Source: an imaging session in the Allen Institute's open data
# Inhibitory neurons in mouse visual cortex hold a steady imprint of a motionless grating

A striped pattern that stays still for seven seconds might be expected to fade from the visual cortex. Inhibitory neurons, which pool input from many neighbours, might be expected to care little about exactly where the stripes lie. In this mouse, at the first stage of training on a visual task, neither expectation held. About half of the inhibitory neurons in the upper layers of primary visual cortex (V1) distinguished two gratings of the same orientation, and the distinction was as strong after eight seconds as after three. The cells' preferences also formed a coarse map across the cortex, as expected if they depend on which part of the pattern each cell sees.

The average of the population hides all this. It shows a brief burst when the grating changes, a dip, and then little. Beneath that average, some cells stay raised and others stay lowered for as long as the picture remains.

## The circuit and the experiment

Cortical inhibitory neurons fall into several families. Parvalbumin (PV) cells inhibit the cell bodies of excitatory neurons, and somatostatin (SST) cells inhibit their dendrites. Vasoactive intestinal peptide (VIP) cells mainly inhibit other inhibitory cells. Lamp5 cells are prominent near the surface, and Sncg cells form a small fifth family. The families differ in their visual responses and in how they follow alertness (Bugeon et al., 2022, Nature). Here all of them carried the calcium indicator jGCaMP8s, so any family name attached to a result below is a guess.

Two-photon imaging followed 821 cell bodies in a patch of V1 400 µm wide. They lay at eight depths from 40 to about 320 µm, roughly layers 1 to 3, and each was sampled 10.7 times a second. Activity is given as ΔF/F, the percentage by which fluorescence exceeds a cell's baseline, and differences are given in percentage points.

The mouse was a water-restricted female nearly five months old. For 15 minutes she faced static gratings that replaced one another without a gap, each change turning the bars through a right angle. The results rest on 120 changes, each followed by a grating that stayed for 5.8 to 11.2 s. In this protocol every change brings free water, whatever the mouse does (Garrett et al., 2020, eLife). About 20 s without gratings, presumably a blank screen, came before and after. Licks were available, but running, pupil size and eye position were not.

There were four gratings, rotated by 0°, 90°, 180° and 270°. Turning a static grating through 180° keeps its orientation and can alter only its phase, that is, where the dark and light bars fall. The screen images were not available, so that shift is inferred from the responses and its size is unknown.

## Half of the cells signal where the bars lie

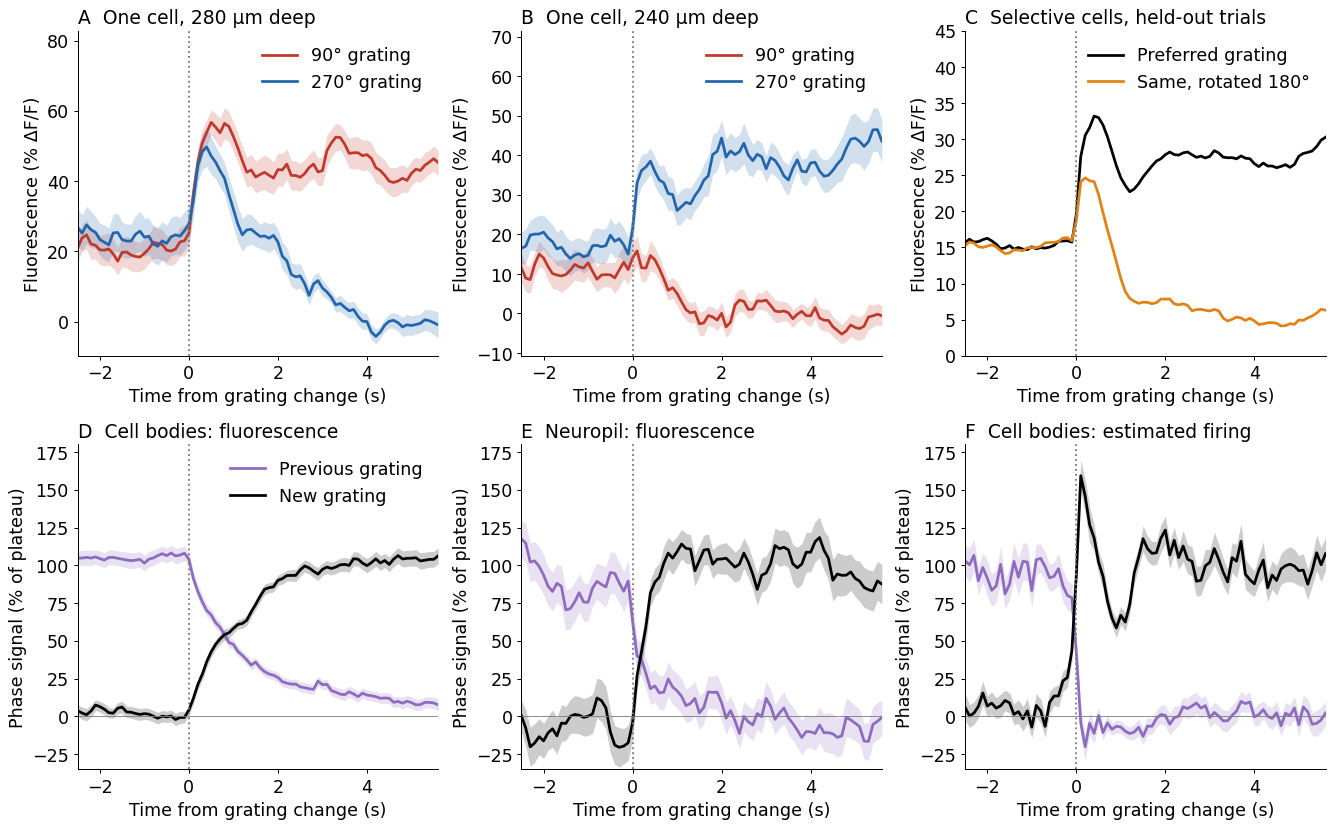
Between 2 and 5.5 s after a change, 444 of the 821 cells (54%) were reliably more active for one grating than for its 180° twin, 44% for the 90° and 270° pair and 24% for the other. When the stimulus sequence was slid out of register with the recording, nearly every offset left no cell passing the same test. Panels A and B show two of the strongest cases, with opposite preferences. Shading around the curves marks standard errors.

The effect was large. Clearly selective cells, chosen on half the trials and measured on the rest, stood at 15% ΔF/F before a change. They settled at 28% under their preferred grating and at 5% under its twin (panel C). The same orientation could therefore push a cell up or down by similar amounts.

Phase mattered about as much as orientation. Twin gratings evoked patterns that differed by 13 points per cell (root mean square), and perpendicular gratings also differed by 13. Among cells with any preference, the second-best grating was the twin of the best in only 30%, close to the one in three expected by chance. Five seconds after a change, a quarter of a second of population activity identified which of the four gratings was showing on 97% of held-out trials.

Licking does not explain the signal, which was undiminished on the 44 trials with no licks in or just before that period. Nor does a general rise in arousal. Discounting the population's shared activity, licking, slow drift and the glow of surrounding fibres raised the selective fraction to 65%. In wholly uncorrected fluorescence it was 39%, so the exact fraction depends on the measure.

Other work finds PV cells broadly tuned for orientation, though neighbouring PV cells differ and are most strongly connected with excitatory cells that respond like them (Znamenskiy et al., 2024, Neuron). Broad orientation tuning need not imply blindness to position. An interneuron that pools many orientations from one small part of the visual field can still be driven differently when a dark bar, a light bar or an edge covers that part. This is the probable explanation here. It would make many of these cells reporters of local light and dark.

## The preferences form a map

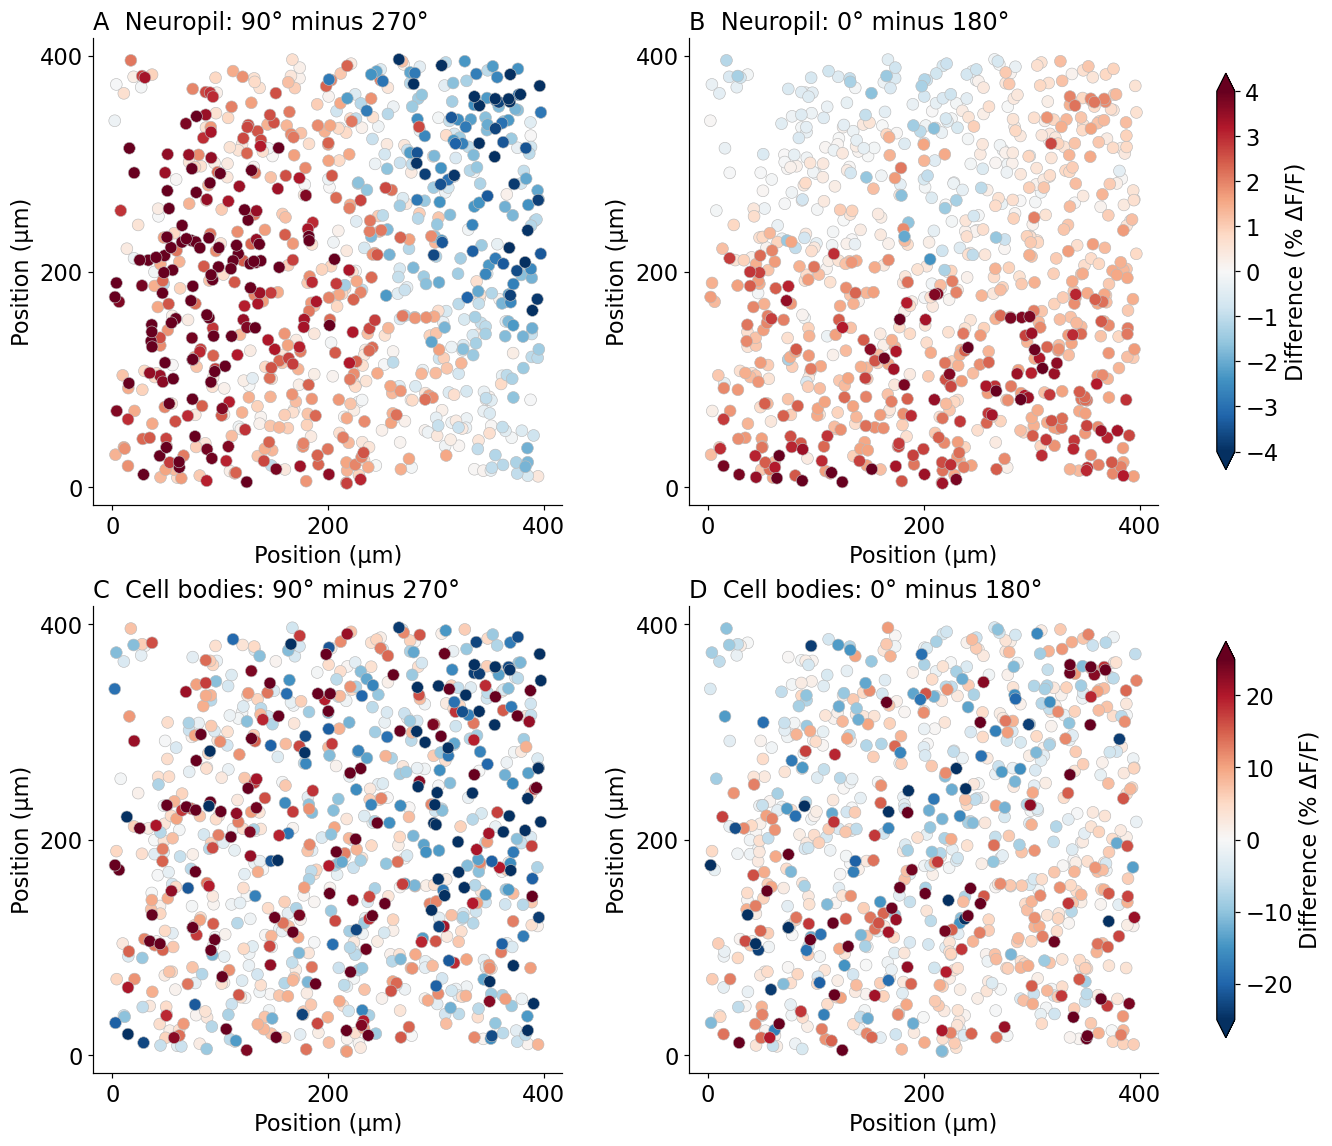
If cells report what covers their part of the visual field, their preferences should shift across the cortex, because V1 is a map of that field. They did. The shift was clearest in the neuropil, the mesh of inhibitory axons and dendrites between the cell bodies. In the figure each dot is a cell or the neuropil around it, seen from above with all depths overlaid.

Neuropil on one side of the patch was more active under the 90° grating, and neuropil on the other side under the 270° grating (panel A). The other pair of gratings produced a weaker gradient (panel B), and it ran at 92° to the first. Perpendicular bars thus gave perpendicular gradients. The two directions were 59° to 111° apart at each of the eight depths, and each moved by no more than 13° between the halves of the session. Neither gradient was matched in 1,000 shuffles of the stimulus labels. Stray screen light or a global change of state would not be expected to draw such a pattern.

Cell bodies followed the map loosely (panels C and D). Among cells that distinguished 90° from 270°, 74% preferred 90° in the third of the patch at one side, and 66% preferred 270° in the third at the other. Position explained about half of the variation in neuropil preference but only 6–8% of the variation among cell bodies, whose two gradients lay 115° apart. For the 90° and 270° pair, cell bodies were most orderly at 200 µm and showed almost no order at the shallowest and greatest depths. Strongly opposed cells often sat close together.

The likely arrangement is a local bias set by the visual map, with much individual scatter around it. Excitatory cells in mouse V1 cluster into domains that favour light or dark (Tring et al., 2022, Nature Communications), and such domains could also contribute. Receptive fields were not mapped here, so whether dark or light bars gave the stronger drive is unknown.

## The imprint switches quickly and then does not fade

In the fluorescence of cell bodies, one imprint gave way to the next slowly (first figure, panel D). The population's phase signal, meaning the difference between its patterns for twin gratings, reached 46% of its plateau at 0.5 s and 90% at 2 s. The previous grating's signal still stood at 45% after one second and at 13% between 3 and 5.5 s.

This slowness appears to belong to calcium, which takes time to accumulate in cell bodies and to clear from them. In the neuropil, whose thin fibres should follow activity more closely, the new signal had reached about 90% by 0.5 s and the old one had fallen to about 20% (panel E). Firing estimated from the cell bodies' fluorescence switched faster still (panel F), although this estimate blurs timing by a few tenths of a second. The new signal overshot its plateau within 0.3 s, sagged to about two thirds of it at 1 s, while the mouse drank, and then settled. The old one was gone within 0.3 s, and at 3–5.5 s it stood at 1%, with a standard error of 4. The circuit thus seems to follow the picture on the screen, with neither a lasting memory of the last one nor a lasting negative afterimage.

Once settled, the signal showed no adaptation. On the 35 longest presentations, its strength in cell-body fluorescence was 94% of the plateau at 2–3 s and 98% at 7–8 s, and estimated firing held up equally well. That implies continuing drive, perhaps from sustained pathways in the retina and thalamus, or from small eye movements that keep refreshing the image.

## A change excites deep cells most and leaves shallow cells lowered

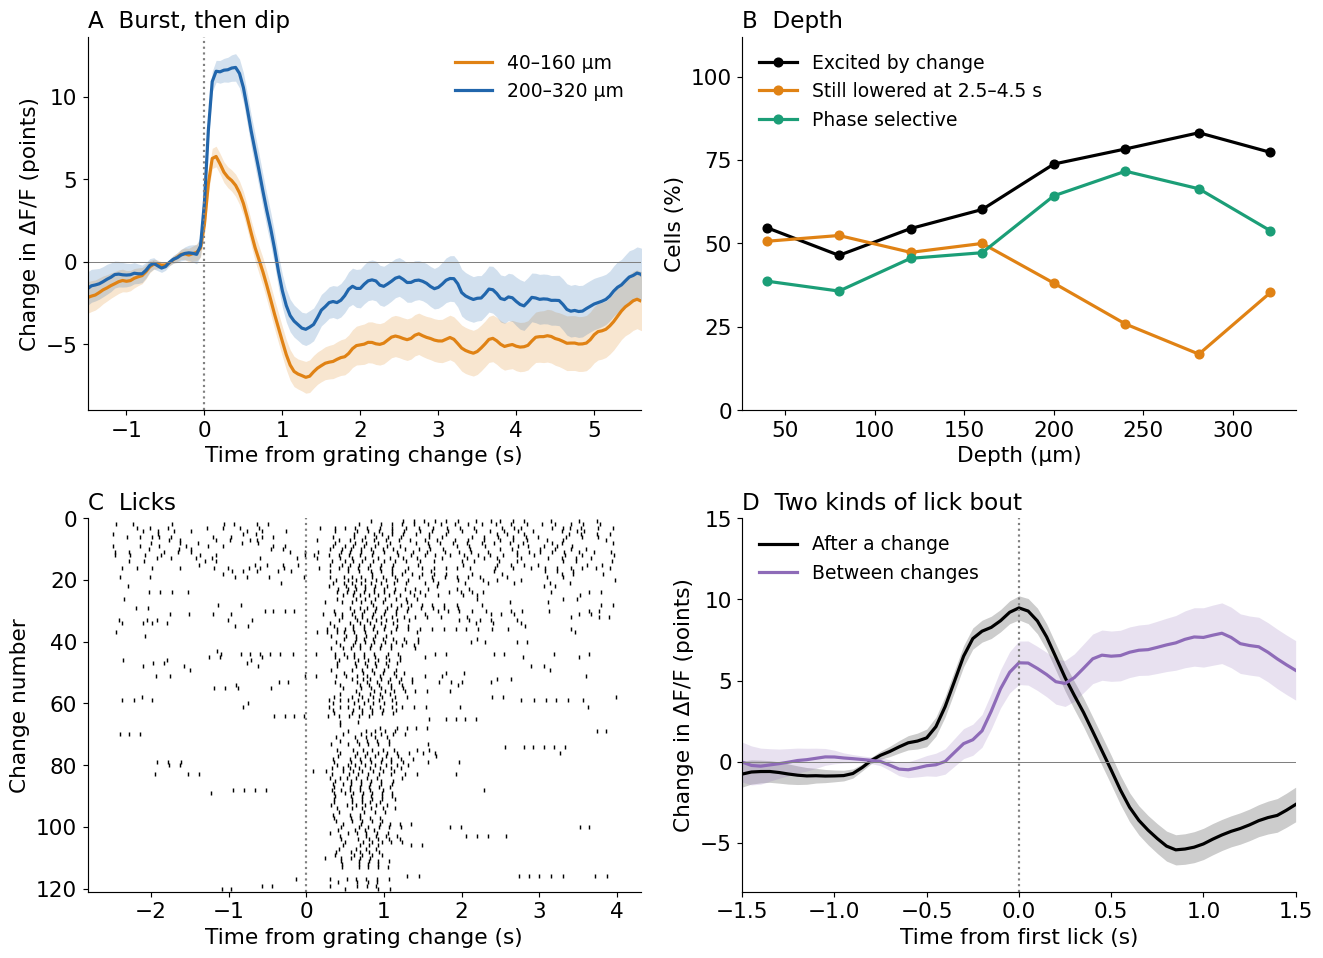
A change, with its water, excited 67% of the cells within half a second and suppressed 4%. Mean activity peaked 9 points above its prior level within about 0.2 s, crossed back at 0.9 s, and reached a trough 5 points below it at 1.3 s. During this dip 56% of cells were reliably lowered and 12% remained raised.

The balance depended on depth (panels A and B). At 200–320 µm, 79% of cells joined the burst, against 54% at 40–160 µm, and the deep burst was twice as large, 10 points against 5. Phase selectivity was also commoner at depth, in 64% of cells against 42%. Shallow cells stayed down for longer. Half were still lowered 2.5–4.5 s after the change, compared with 28% of deep cells (40% and 19% by a stricter test). These differences persisted among the cells with the cleanest signals, although the shallow and deep planes were recorded through different detector channels and the burst doubled exactly at that boundary.

This lowering is measured from a level that builds up late in each interval, and it was absent over the first 30 changes, when the mouse licked most. In the two shallowest planes, activity was flat from 2 to 5 s and then climbed about 6 points by the next change, against about 1 point in the deepest three. The climb began shortly before a change became possible, and VIP cells ramp up before expected images in trained mice (Garrett et al., 2020). But licking did not rise as the next change approached, and a mouse that resumes moving after a drink could produce the same climb without expecting anything.

The changing mixture of cell families could produce this depth profile. PV and SST cells, which receive strong visual drive, become commoner with depth. VIP and Lamp5 cells make up more of the shallow population, and both can be inhibited by SST cells.

## Licking accompanies both rises and falls in inhibitory activity

The mouse licked within a second of 114 of the 120 changes, with a median delay of 0.37 s (panel C). The burst began before the tongue arrived. On the 75 trials with no licks from 1 s before to 0.3 s after the change, its first 0.2 s was nearly full size, 6.2 points against 6.8 overall. Against a purely visual reading, it was only about 3 points on the six trials without a prompt lick, although most of those began from unusually high activity.

Licks between changes offer a comparison without a new picture or scheduled water (panel D). Activity rose just ahead of these too, including in most of the cells that burst at changes, although the sizes of the two responses were only weakly related across cells. About a second into 52 such bouts, the population was 7 points above its earlier level. At the same point in bouts that followed a change, it was 5 points below. The contrast survived allowance for the starting level.

The dip is therefore not an automatic consequence of starting to lick. It could reflect inhibition among interneurons after the burst, or a mouse that stops moving in order to drink. The bouts after changes were longer, typically seven licks against two, and picture and water always came together, so the session cannot decide. Reward activates most VIP cells across the cortex in early learning (Szadai et al., 2022, eLife), but this mixed population's activity fell during drinking.

Shared fluctuations were strong throughout. A single pattern, in which 97% of cells moved in the same direction, accounted for a third of the variance in slow activity. It probably reflects arousal or running. The phase signal was about 35% stronger in the more active half of trials than in the quieter half, so this common state seems to scale the imprint.

## Some cells are held down for most of the 15 minutes

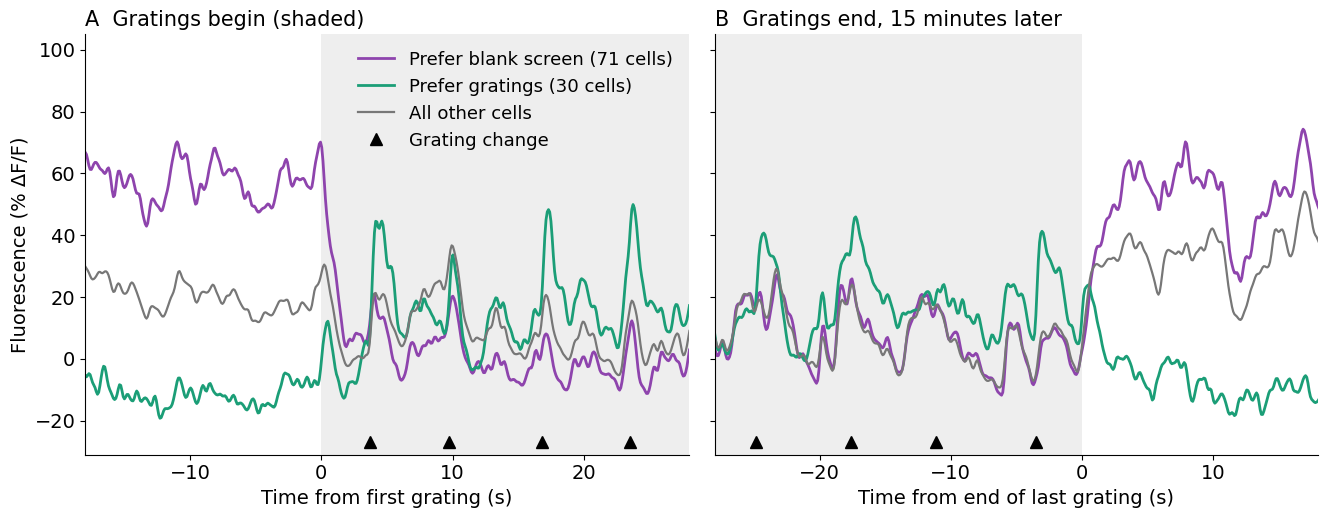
The ends of the session revealed a group that the changes alone would have disguised. Seventy-one cells (9%) were more active in both blank periods than in nearly any equally long stretch with gratings. Fewer than 1% of pairs of stretches from within the grating period yielded so many. The group averaged 57% ΔF/F before the gratings, 12% during them and 54% afterwards. Its activity fell halfway within about a second of the first grating and recovered halfway within about a second of the last one ending.

The rest of the population also rose in the final blank, from 17% to 33%, but general excitation explains only part of the preference. Cells picked from the first blank alone averaged 50% in the second. In stretches with gratings when the whole population was as active as in the final blank, the 71 cells reached just 27%, and they approached their blank level only in brief, stronger surges. They were commonest at 200–240 µm, where they made up 17% of cells, against 6% elsewhere.

A grating change excited 72% of them, much as it did other cells. Measured against the preceding second, they look like cells driven by gratings. Measured against a blank screen, their burst is a small bump on a deep, sustained suppression. A smaller group of 30 cells (4%) did the opposite, falling quiet in both blanks, and nearly all of these responded to changes.

High-contrast gratings are known to drive SST cells and suppress many VIP cells (Millman et al., 2020, eLife), and large gratings suppress Sncg cells (Bugeon et al., 2022). A reasonable guess is that the smaller group includes SST cells that hold the larger group down. There were only two blank periods, though, and both lacked water as well as gratings.

## Licking changed while the stimulus code held

Licking in the two seconds before a change fell from 2.2 licks per second over the first 20 changes to 0.1 over the last 20. The bout after each change persisted, although it weakened from 5.9 to 4.0 licks per second and came no sooner. The mouse may have learned when water was available, or may simply have become less thirsty. She could also have been responding to the water itself.

The stimulus code stayed put. Patterns from the first 40 gratings identified 39 of the last 40. The phase signal was weaker in the first third of the session, at 83% of its average, than in the later thirds, at 112% and 107%, and it did not wear down with repetition. The earliest part of the burst shrank from 9 points in the first quarter of the session to 5 in the last, but unevenly, and the trend across trials was borderline. Its size did not depend on how long the previous grating had stayed.

One result resembled learning. In a few dozen cells the response at 0.3–0.8 s changed over the session, more often growing than shrinking. Without the first 30 changes, or with licking allowed for, few or none showed a trend. Fast plasticity is possible, but the change in behaviour is the simpler explanation.

## What this suggests about the circuit

In this one mouse, inhibitory neurons in upper V1 carried three signals at once: a brief, widely shared response to each rewarded change, a slow common fluctuation, and a persistent pattern specific to the picture on the screen. Excitatory cells were not recorded, so the effect of that pattern is unknown. One possibility is that steady, position-specific inhibition offsets the steady drive from an unchanging scene and leaves excitatory cells ready to report the next change. If so, shifting the bars without turning them should release a predictable set of excitatory cells, in places that the inhibitory map marks out beforehand.

